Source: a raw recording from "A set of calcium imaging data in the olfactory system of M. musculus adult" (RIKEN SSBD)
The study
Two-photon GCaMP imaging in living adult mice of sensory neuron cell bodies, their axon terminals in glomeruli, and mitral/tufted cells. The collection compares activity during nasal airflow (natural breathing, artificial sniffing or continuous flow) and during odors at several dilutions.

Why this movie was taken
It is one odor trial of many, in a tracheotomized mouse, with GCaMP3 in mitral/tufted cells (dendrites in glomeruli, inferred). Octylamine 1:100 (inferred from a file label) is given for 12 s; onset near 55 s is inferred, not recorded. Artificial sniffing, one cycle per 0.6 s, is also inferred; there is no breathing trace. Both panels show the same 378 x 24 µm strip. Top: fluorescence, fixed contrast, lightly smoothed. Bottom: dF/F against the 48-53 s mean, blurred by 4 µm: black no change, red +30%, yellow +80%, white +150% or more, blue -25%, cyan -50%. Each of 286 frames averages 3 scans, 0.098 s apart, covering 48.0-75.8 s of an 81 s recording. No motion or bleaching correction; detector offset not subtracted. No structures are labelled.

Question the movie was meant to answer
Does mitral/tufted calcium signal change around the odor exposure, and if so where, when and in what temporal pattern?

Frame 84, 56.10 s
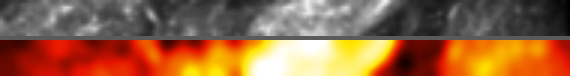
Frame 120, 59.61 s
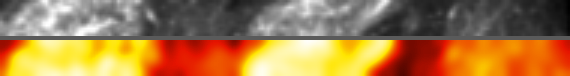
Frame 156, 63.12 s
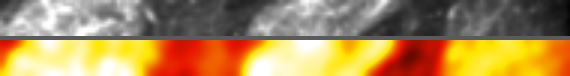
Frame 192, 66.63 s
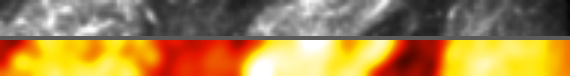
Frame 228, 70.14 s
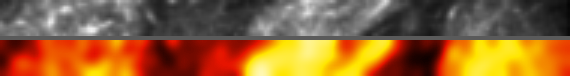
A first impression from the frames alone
Tufts in one glomerulus lose sustained calcium while their sniff-rate beats grow; the neuropil beyond the dark band gains sustained calcium under constant beats. Seen: between about 62 and 67 s the bright-spot patch sinks from about 125% to 80% above baseline while its 0.6 s swing grows from about 10% to 13-18%. Over the same sniffs the neuropil beyond the dark band raises its mean with an almost fixed swing, and the central patch lowers its level without losing beats. Simple adaptation of one drive should shrink both components. Known: glutamate input can facilitate, adapt or become tonic in different glomeruli. Inference: sustained and sniff-paced components may have separate controls, for example slow tuft depolarization or tonic receptor firing versus phasic receptor volleys. A dull alternative is that an indicator near its ceiling compresses beats at high levels and releases them as the level falls. That fits the bright-spot patch but not the central patch, which beats strongly at an equal or higher level.

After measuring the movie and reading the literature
Smell patch: steady signal falls, sniff beats grow
In one of four trials, a patch of mouse smell-relay dendrites lost part of its steady calcium signal while its small sniff-by-sniff beats tripled; the other three trials did not clearly repeat this, but a neighbouring patch gained steady signal under unchanged beats in all four.

Mitral and tufted cells receive odor as a train of sniffs, and their dendritic calcium has a slow level and a beat at the sniff rate. Do the two rise and fall together? In this field they do not, but the most striking example is clear in only one of four trials.

In trial 1 the first reader's description holds. Between 60.5 and 65.7 s the bright-spot patch falls from 111% to 81% above baseline while its beat grows from 5% to 16%. The central patch falls from 125% to 109% with its beat kept. The tissue beyond the dark band climbs from 65% to 87% with its beat unchanged. A constant beat planted on the patch's own trend and noise never gave the observed threefold ratio in 1000 runs, and the colour panel and never-clipped pixels agree. Growth covers 99% of patch pixels.

An indicator near its ceiling predicts one beat size at one calcium level. In trial 1, at the same level, beats are about 0.065 rising and 0.20 falling, in all five strips. The late beats also arrive earlier, by about 48 ms against the neuropil. Memory in the indicator, or two overlapping cell groups, remain possible.

The repeats go against the bold claim. Trial 2's ratio of 1.8 falls inside the range a constant beat would give; trial 4 gives 0.85; trial 5 gives 0.30, a real decrease. The patch's response shrinks from trial to trial, and the field moved about 7 um between trials 2 and 4, so adaptation and focus cannot be told apart. The phase also fails as a rule: it advances without growth in trial 4 and not at all in trial 5.

What repeats is plainer. In four of four trials the right-hand tissue gains level with beats within 6%, and the central patch loses level with beats within about 10%, though in trial 5 its beat does decline. So level and beat are separable here, in one field of probably one mouse. The cause is untested.

This is largely expected. Glutamate input to these dendrites adapts, facilitates or stays tonic, differently between glomeruli, with variable coupling to breathing. Drugs can exchange inhalation transients for tonic signal, and hyperpolarising these cells can unmask a silent respiratory rhythm. The source paper could not be opened.

My reading: known diversity, with one striking trial. Rested repeats at a fixed focal plane, with receptor-terminal and glutamate imaging in the same patch, would decide it.

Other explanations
1. Static indicator ceiling. Trial 1: about 10%, because matched-level beats differ threefold and a memoryless curve cannot do that. Trial 2: not excluded; rising/falling differ modestly (0.086 vs 0.136 at 0.93) and not at 0.6-0.7. In its favour, growth appears only in high-peak trials and beats dip at peak level. Against it, the central patch beats strongly at equal or higher level.
2. Linear kinetics: under 5%; a fixed filter scales a 0.6 s beat by a constant. Calcium-dependent kinetics with memory are untested.
3. Light from neighbours: 5%; their beats are constant and differently phased, and the central beat outlasts the patch's.
4. Motion or focus: 5% in-plane. Axial motion cannot be measured. The field shifted about 10 px (7 um) between trials 2 and 4, and texture agreement between them is only r=0.70 (0.87-0.89 for other cross pairs), so focus may explain the failures in trials 4-5 as well as adaptation can.
5. Two overlapping cell groups in the patch: about 25%, untested; no spatial separation seen (gain vs level drop r=0.46).
6. Slow build-up of a sticky amine at the epithelium: about 25% as cause of the slow rises; untestable without a delivery trace.
7. One-off state change (sniff flow, anaesthesia) in trial 1: partly countered by constant beats in neighbours; not excluded for a single glomerulus.

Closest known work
NEAREST, PMC8059884 (opened, passages read): glutamate onto mitral/tufted dendrites. Same: facilitating, adapting and tonic patterns differ between glomeruli for one odor; respiratory coupling strong or absent; calcium follows glutamate. Left as new: opposite changes of level and beat inside one exposure, seen in one trial, plus level rising under constant beats in 4 of 4 trials of one field. I read passages, not the whole paper.
PMC8578712 (opened, passages): receptor terminals show inhalation transients on a sustained signal; glutamate-receptor block can replace transients by a tonic signal. Same: components are separable. Differs: by drug.
PMC3432043 (opened, passages): respiratory membrane oscillations in rat mitral/tufted cells can be silent at rest and unmasked by hyperpolarisation. Same: a way for lower tonic drive to reveal beats. Differs: injected current, single cells, no calcium.
PMC4585128 (opened, passages; abstract): glomerular habituation from reduced peripheral input. Same: decline over repeats. Differs: wide-field response amplitude.
PMC4672005 (opened, passages): mitral/tufted temporal profiles change with concentration and adaptation. Differs: spikes, awake.
PMC6597857 (abstract only): calcium dynamics after a single inhalation.

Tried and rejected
Rejected for trial 1: neighbour contamination, clipping, repeated frames, offset (rescales, leaves ratios), broadband noise and fit bias, static ceiling, a few odd pixels.
Dropped from my first draft: trial 2 as a weak repeat (inside the constant-beat range), and phase advance in trial 2 (75 to 65 deg against the neuropil, error 13 at the early point). The central patch is an imperfect clock: the neuropil moves 12-16 deg against it in trials 1-2, so phase is now given against both.
Correction: registration outliers (sd 0.4-0.6 px) fall in trial 2 at 70-75 s and in trial 4 at 50-55 s, the latter overlapping trial 4's baseline.
A motion script failed in a check and was rerun in a check.
Processing: averaging 3 scans weakens a 0.6 s beat by a constant factor and cannot make it grow; smoothing mixes neighbours but their beats are constant; the excerpt omits 0-48 s, so a slower drift or earlier history is unseen; no raw file was checked.

